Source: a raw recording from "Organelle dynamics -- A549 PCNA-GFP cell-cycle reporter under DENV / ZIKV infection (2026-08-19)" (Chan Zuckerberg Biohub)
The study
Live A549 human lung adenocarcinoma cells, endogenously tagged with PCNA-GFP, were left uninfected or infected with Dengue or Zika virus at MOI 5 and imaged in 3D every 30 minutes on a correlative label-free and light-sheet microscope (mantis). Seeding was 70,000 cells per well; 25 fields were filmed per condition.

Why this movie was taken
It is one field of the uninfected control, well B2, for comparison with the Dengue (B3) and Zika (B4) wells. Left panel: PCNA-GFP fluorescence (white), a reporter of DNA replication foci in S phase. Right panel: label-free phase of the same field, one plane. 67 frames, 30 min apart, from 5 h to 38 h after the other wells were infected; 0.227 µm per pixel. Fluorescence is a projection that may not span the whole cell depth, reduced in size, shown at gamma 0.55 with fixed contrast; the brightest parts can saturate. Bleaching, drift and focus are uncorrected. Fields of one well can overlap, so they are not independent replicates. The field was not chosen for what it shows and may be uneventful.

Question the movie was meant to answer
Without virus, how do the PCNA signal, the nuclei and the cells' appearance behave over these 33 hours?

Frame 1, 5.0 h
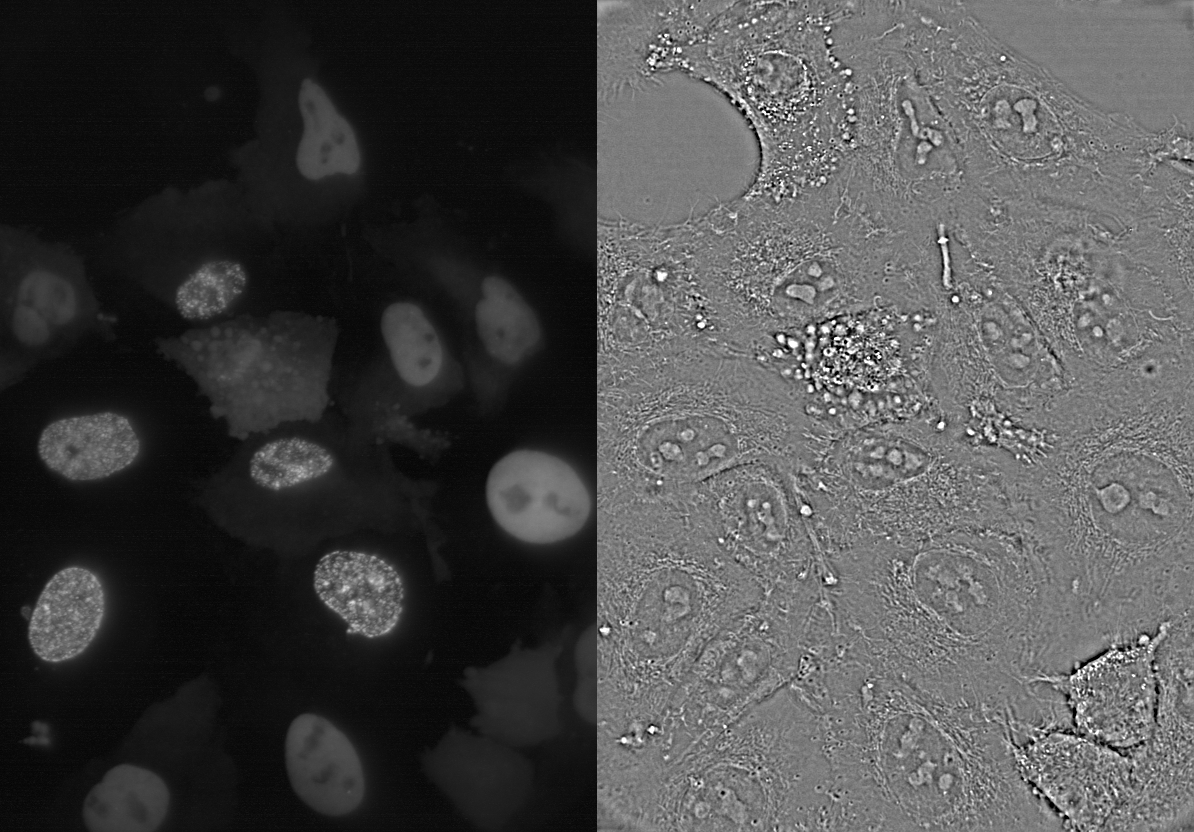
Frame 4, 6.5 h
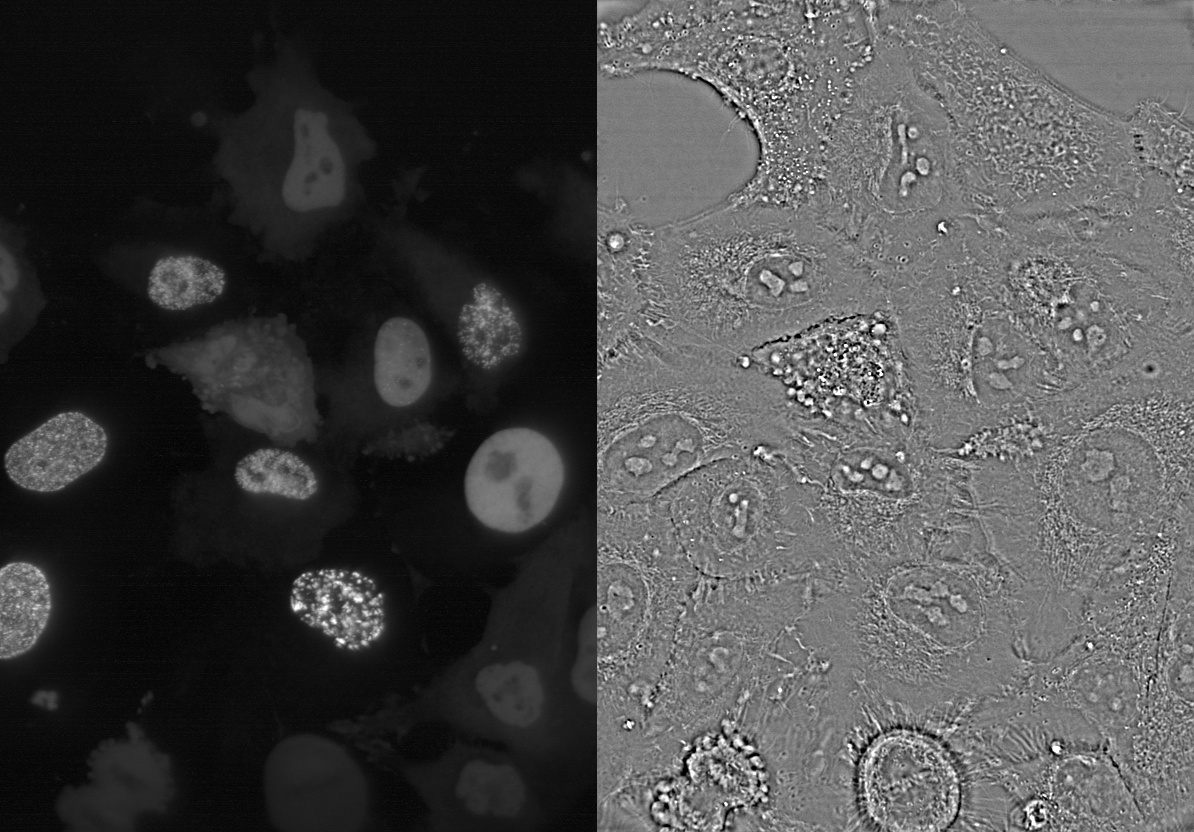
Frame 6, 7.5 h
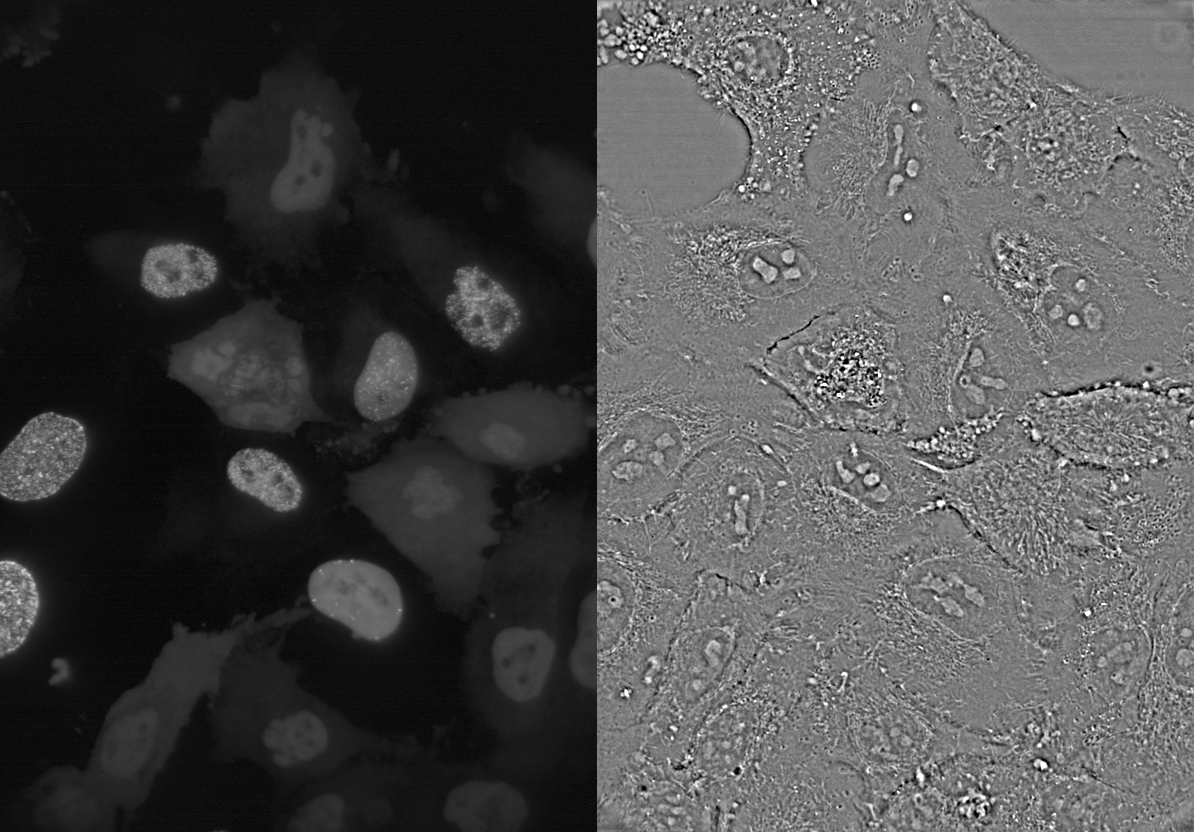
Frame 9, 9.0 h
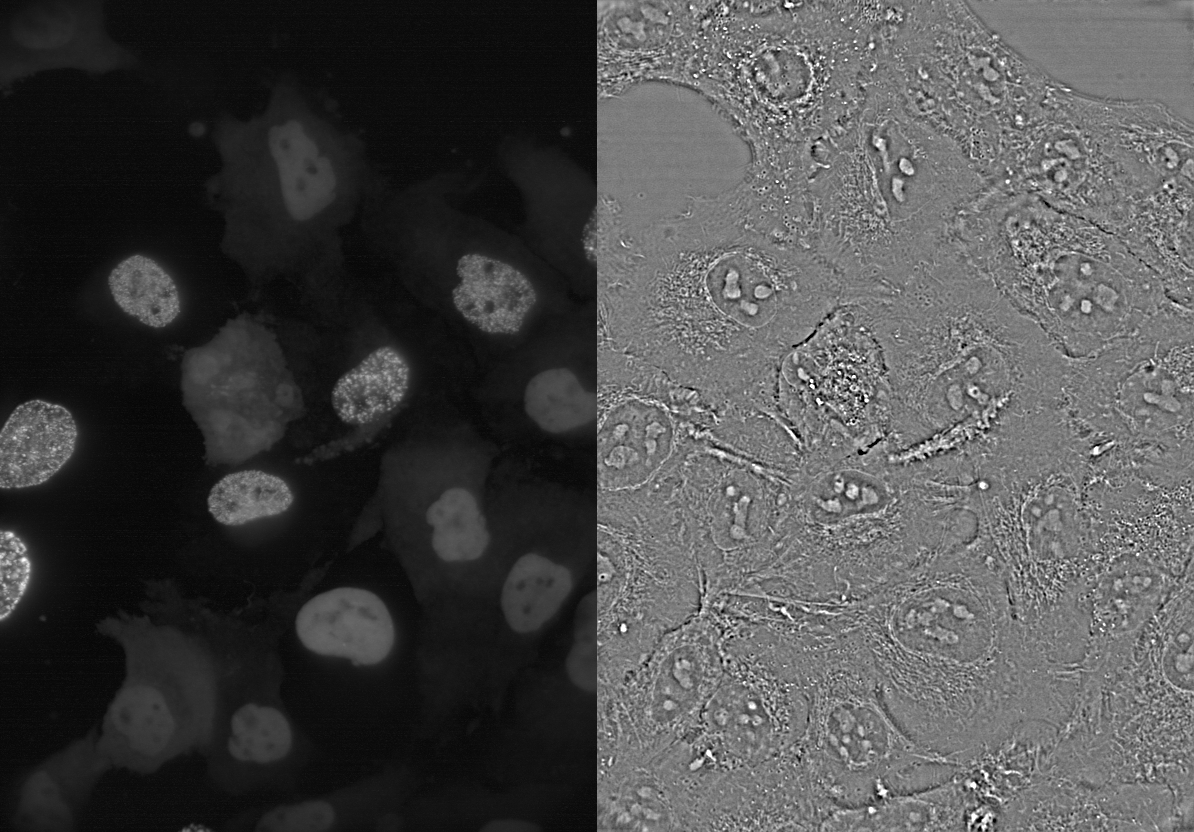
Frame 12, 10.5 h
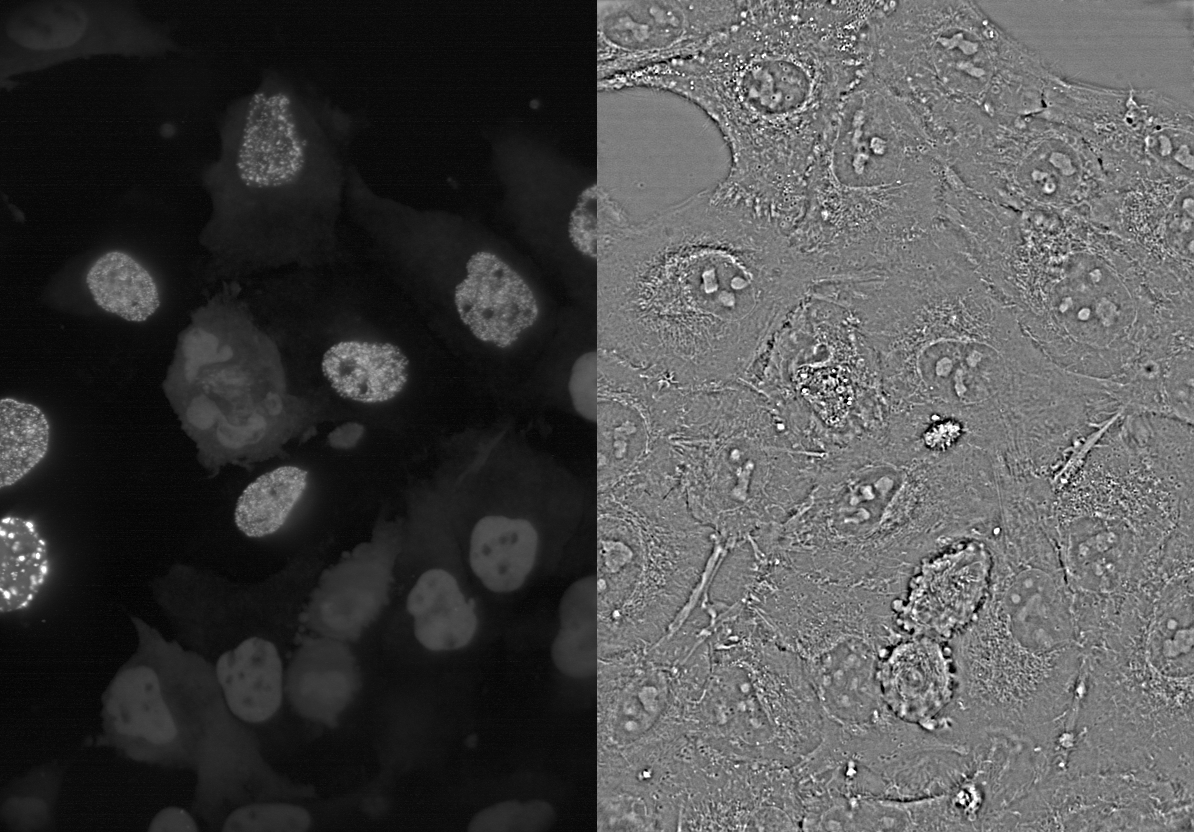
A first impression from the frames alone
A fragmented cell slowly rebuilds import-competent nuclei and consolidates them into two joined lobes. Seen: at 5 to 6.5 h PCNA-GFP is cell-wide with only small bright spots. Several rounded PCNA-rich bodies are clear by 10.5 to 12.5 h. By about 22 to 24 h these have become one curved nucleus plus one rounded companion, and the vesicle load falls. Ordinary daughters in this field resume PCNA import within about 0.5 to 1.5 h, so this recovery is far slower. Known: A549 cells are usually p53 wild type, and abnormal mitosis often leads to arrest. This cell later replicates instead. Inference: separate micronuclei may swell, touch and merge or be pressed together. A cell that looked close to dying was not. The start of the event lies before the movie.

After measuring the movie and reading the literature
A lumpy nucleus draws together and later replicates
In one uninfected lung cancer cell, a nucleus that looked like several lumps slowly sharpened, drew together into a joined two-lobed shape, and after at least 22.5 hours on film showed DNA-copying spots in all its visible lobes; whether separate pieces truly fused could not be tested.

The tests that would decide the main claim could not be run: no 3D stack, DNA or envelope marker, or exchange test is available, and the cell's preceding mitosis was not filmed. Infected movies were not opened. Fusion of separate nuclei is therefore not shown.

What is seen, in 1 cell and 1 of 5 movies, is this. An uninfected A549 cell begins blebbed, with a granule-filled centre and PCNA-GFP through the cell. Nuclear bodies are visible by 6.5 h, blur when the cell re-blebs at 8.5 h, and are clear at 9.5-12.5 h as about four to six lumps in a C around the granules. By 22.5 h the C has closed into a rounded lobe joined to a curved one.

Nuclear contrast rose slowly but unevenly: 1.8 at 6.5 h, 2.8 at 7.5 h, 1.75 at 8.5 h, above 4 from 11.5 h, 11 at 21.5 h. Three daughter tracks from two divisions reached about 4 in 1 to 3 h. These are hand-placed single measurements. The fall during re-blebbing shows that thickness matters, and in one partly similar pair in field 0036 nuclei outlined in phase stayed faint in PCNA. Slow import is an inference.

The raw data were projected, and this could have produced part of the picture: overlap can make lumps look bridged, folds can look like seams, and cytoplasm above a nucleus lowers contrast. It would not easily produce the change to replication foci.

Between 27.5 and 28 h foci appear in all visible lobes; intensity spread jumps from 0.17 to 0.44. This followed at least 22.5 h on film. In the same movie 8 daughter nuclei reached foci about 4-13 h after division, but 1 more had none after about 20 h (by-eye tracking; checks and supplied sheets). The delay is long, not unique.

Against merging, a seam persists and the constriction lasts to the end. Strands at frames 11-15 suggest some lobes were already connected. Lobed nuclei also follow filmed divisions in this movie and field 0004, and some of those cells replicate within hours, so lobing alone does not explain the delay.

The best account, about 70%, is an abnormal mitotic exit before filming, with a lobed, perhaps partly fragmented nucleus closing up in G1. The nearest paper opened, PMC13672370, describes deformed nuclei after mitotic slippage; PMC9957731, abstract only, reports fragmentation and nuclear fusion. What remains new is one uncontrolled example of lobes closing and then replicating. The cell neither died nor stayed out of S phase; later division is unknown.

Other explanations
1) One connected lobed nucleus throughout, seen in part by the projection: about 45% for the main bodies (compatible with the best explanation). For: strands at frames 11-15; lobed daughters are common. Against: the small right-hand body looks isolated for several frames.
2) Early contrast low because of cell thickness and blebbing: contributes, about 60%. For: the ratio falls from 2.8 to 1.75 as the cell re-blebs; in 0036, nuclei outlined in phase are faint in PCNA. Against: footprint (690-940 µm2) and total signal (650-1050) show no clear trend while cytoplasm roughly halves; but masks cut the cell differently in each frame.
3) True fusion of separate micronuclei: about 15%. For: the right-hand body becomes bridged. Against: lasting seam and constriction; touching or overlap in projection suffices.
4) Cell-cell fusion or engulfment: under 5%; no such event seen.
5) Focus drift or bleaching as the whole cause: under 5%; neighbours stay sharp.

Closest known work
Nearest opened: PMC13672370 (passages). RPE-1 cells after mitotic slippage form deformed nuclei in G1, with microtubules at invaginations. Same: deformed nuclei after an (here only inferred) abnormal mitotic exit. Differs: slippage known, H2B marker; the passages read do not describe lobes closing up followed by PCNA foci. Left as new: one A549 example of closing-up followed by foci in all lobes, without cause or mechanism.
PMC9957731 (abstract only): time-lapse of polyploid giant cancer cells with nuclear fragmentation, micronuclei, nuclear fusion and restitution endomitosis; probably nearest in kind. Different tumour model.
PMC6199859 (abstract only): drug-induced A549 polynucleate cells that divide again after release.
PMC13761373 (opened passages): small nuclear blebs form within about 12 h of mitosis; about half reabsorbed. Fibroblasts.
PMC4350100 (abstract only): nuclear lobulation from defective reassembly.
PMC10822581 (abstract only): toroidal nuclei.

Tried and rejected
Automatic Otsu masks lost the bright lobes. Fixed-threshold body counts failed because the granular patch bridges bodies; counts are by eye. Frame-difference test for repeated frames invalid (byte wrap); no duplicates noticed by eye. Ploidy from total PCNA: about 480-500 for the lobed nucleus at frames 36-38 against roughly 270-350 for ordinary early-G1 nuclei, but 384-431 for the same nucleus at frames 40-45; phase, depth and shape dominate, so no ploidy claim. The claim that this cell's G1 is uniquely long was withdrawn: 1 of 9 followed daughters also lacked foci for about 20 h. Per-lobe S-phase timing not measured. No infected movie opened.

